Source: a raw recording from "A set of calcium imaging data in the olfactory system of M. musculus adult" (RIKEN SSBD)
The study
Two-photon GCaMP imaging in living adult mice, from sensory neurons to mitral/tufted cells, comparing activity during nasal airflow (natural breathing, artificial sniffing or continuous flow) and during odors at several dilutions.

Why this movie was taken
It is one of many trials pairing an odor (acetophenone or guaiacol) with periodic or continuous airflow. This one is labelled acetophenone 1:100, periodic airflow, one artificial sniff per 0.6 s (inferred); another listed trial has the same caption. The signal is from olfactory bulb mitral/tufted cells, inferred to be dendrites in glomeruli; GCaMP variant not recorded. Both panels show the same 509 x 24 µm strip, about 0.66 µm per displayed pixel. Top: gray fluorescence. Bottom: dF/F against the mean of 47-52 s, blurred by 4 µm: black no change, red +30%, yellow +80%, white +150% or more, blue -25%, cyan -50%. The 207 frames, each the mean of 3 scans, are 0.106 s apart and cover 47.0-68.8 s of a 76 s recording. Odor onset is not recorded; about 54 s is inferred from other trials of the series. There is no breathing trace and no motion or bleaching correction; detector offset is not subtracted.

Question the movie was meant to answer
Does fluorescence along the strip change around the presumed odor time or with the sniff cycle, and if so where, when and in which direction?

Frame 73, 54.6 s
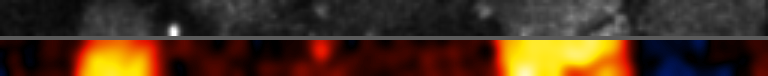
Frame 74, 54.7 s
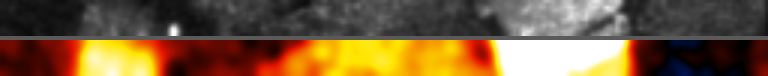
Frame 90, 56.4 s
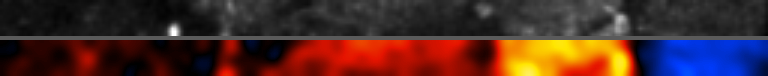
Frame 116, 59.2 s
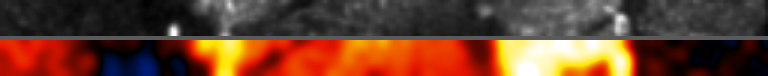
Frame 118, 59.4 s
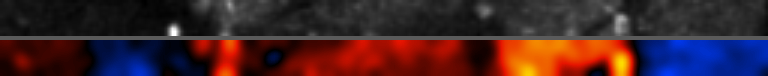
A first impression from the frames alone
A first-responding glomerulus is silenced by acetophenone, stays below baseline to the end and loses its airflow pulse. Frames: mitral/tufted calcium here jumps with the first odor volley (about +65-80%, then about +100%), fades within about 2 s, falls below baseline while odor continues, and holds near -17% for about 8 s after the last volley, within almost the same footprint that ignited. Earlier notes: its airflow pulse falls from about 4% to 0.5%, the other periodic acetophenone trial repeats this, and guaiacol trials do not. Inference: strong early drive flips this glomerulus into a lasting off state, by presynaptic GABA-B/dopamine inhibition of its sensory terminals, depolarization block or desensitization of the sensory neurons, or an after-hyperpolarization. Loss of the pulse suggests that input or excitability is gone, not merely that baseline moved. Because detector offset was not subtracted and this glomerulus is dim at rest, -17% may hide a much larger loss of resting calcium.

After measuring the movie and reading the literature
An odor switches one glomerulus off after exciting it
In what appears to be one mouse, acetophenone briefly excited one of the olfactory bulb's input modules (a glomerulus), whose resting calcium signal then stayed below its starting level for about 8 seconds after the odor ended in all three acetophenone trials, with its airflow rhythm almost gone in the two trials where a rhythm could be measured.

What is untested comes first: no blank trial, no dose series, no sensory-terminal recording and no calcium-independent signal are available, so the cause is inferred. One result also went against my first reading. A different field, G3, loses 84-92% of its airflow pulse after guaiacol in 2 of 2 periodic trials, with baseline unchanged. Loss of the pulse is therefore not special to this glomerulus. The baseline fall is.

Before odor, the small dim glomerulus E pulses with each artificial sniff, about 4% dF/F. Acetophenone ignites it in the same frame as its large neighbour. The response fades within 2-3 s while odor volleys continue; the right part is below baseline from 57.4 s and the left edge only after the last volley. E then sits at -17 to -19% in 3 of 3 acetophenone trials and within 2% of zero in 3 of 3 guaiacol trials. The depressed footprint matches the ignited one (r = -0.87 to -0.96). No other block of tissue falls below -10%. The pulse in E falls 86-87% in 2 of 2 testable trials while G2 and G5 keep theirs. Under continuous flow the baseline still falls, so more than pulse-driven calcium is lost.

The display averages three scans and blurs by 4 µm. Neither can make a step with glomerular edges, a drop present with one odor only, or loss of the 0.6 s rhythm in one region of the same frames. White clipping at +150% hides how hard G3 and G4 were driven; it does not affect post-odor values. The excerpt stops at 68.8 s, so recovery is unseen. The 62% drop against display black is not calibrated.

Sensory neurons that stop firing would explain both losses in E, because resting glomerular calcium depends partly on them (PMC13116878). G3 complicates this: its pulse goes but its baseline stays. Strong-drive inhibition or a postsynaptic off state stay open. Since guaiacol was weaker in dilution and drove E about half as much, odor identity, dose and drive cannot be separated.

The nearest paper opened, PMC8059884, reports adapting and biphasic glomerular responses. What is left as new is a post-odor state of about 8 s that includes the airflow response. The claim covers one glomerulus in what appears to be one mouse, and the probable source paper, which may plot it, could not be read.

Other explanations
1. Presynaptic GABA-B/D2 inhibition of terminals (about 18%). For: confined to one glomerulus, and G3's pulse loss after strong guaiacol drive makes strong-drive inhibition more plausible than I first judged. Against: G4, driven hard by both odors, keeps or gains pulse; neither G3 nor G4 drops in baseline.
2. M/T after-hyperpolarization, depolarization block or lasting postsynaptic inhibition (about 22%). For: signal is inferred to be M/T dendrites; strongly driven G3 also loses pulse. Against: must involve the whole footprint for about 8 s. Not excluded.
3. Lingering acetophenone blocking the receptor: a sensory variant, not separable.
4. Focus drift, motion, bleaching, blood absorption (about 4%). Against: spot moves under 0.5 px in Acp12 and Acp11 with brightness -6% and +4%. It moves 1.5 px in Acp9, but that movie shows the same drop. No other block falls below -10%. There is no calcium-independent channel.
5. Rendering artefact (under 2%): no duplicate frames, both panels agree.
6. Loss of airflow to the nose: against, since G2 and G5 keep pulsing in 2/2 periodic acetophenone trials.

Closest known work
Passages read, not whole papers.
NEAREST: PMC8059884 (opened). Glomerular glutamate and M/T calcium: adaptation can be stronger at high concentration; biphasic excitatory and suppressive glutamate responses in 3.5% (26/748) of pairs; authors suggest sensory adaptation or receptor inhibition. Same: excitation and suppression in one glomerulus. Differs, and left as new: its suppression window ended 0.5 s after odor, and no post-odor loss of an airflow pulse appears in the passages read.
PMC13116878 (opened): resting glomerular calcium depends on sensory firing and airflow; removed by TTX, ablation or nose plug, not by a preceding odor.
PMC8474650 (opened): M/T glomeruli adapt more than their input, which supports a bulbar contribution; 9/500 suppressed.
PMC8092659 (opened): prolonged depolarization inactivates sensory sodium channels in NCKX4 mutants; mechanism only.
PMC5719977, PMC5890244, PMC7335155, PMC9352350, PMC6397952: opened; background adaptation, M72 and acetophenone, antagonism, sensitivity map, concentration steps. No matching result in passages read.

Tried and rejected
Withdrawn from my first version: that pulse loss in E is exceptional among driven glomeruli. G3 after guaiacol loses its pulse too, 2/2 (already visible).
Weakened: 'strong drive does not cause it'. This holds for baseline (G3 and G4 do not drop) but not for pulse.
First reader: 'first-responding' is a tie.
Drift and spot brightness: too small or inconsistent. Duplicate frames: none. Global airflow loss: G2 and G5 pulse on.
Positive control for the lock-in: it finds the pulse in E before odor and in E after guaiacol, and G5 after odor, and none in E under continuous flow.
Spill-over regression: over-corrects, suggestive only.
Not possible here: recovery time, blank trial, dose series, offset subtraction, calcium-independent channel.

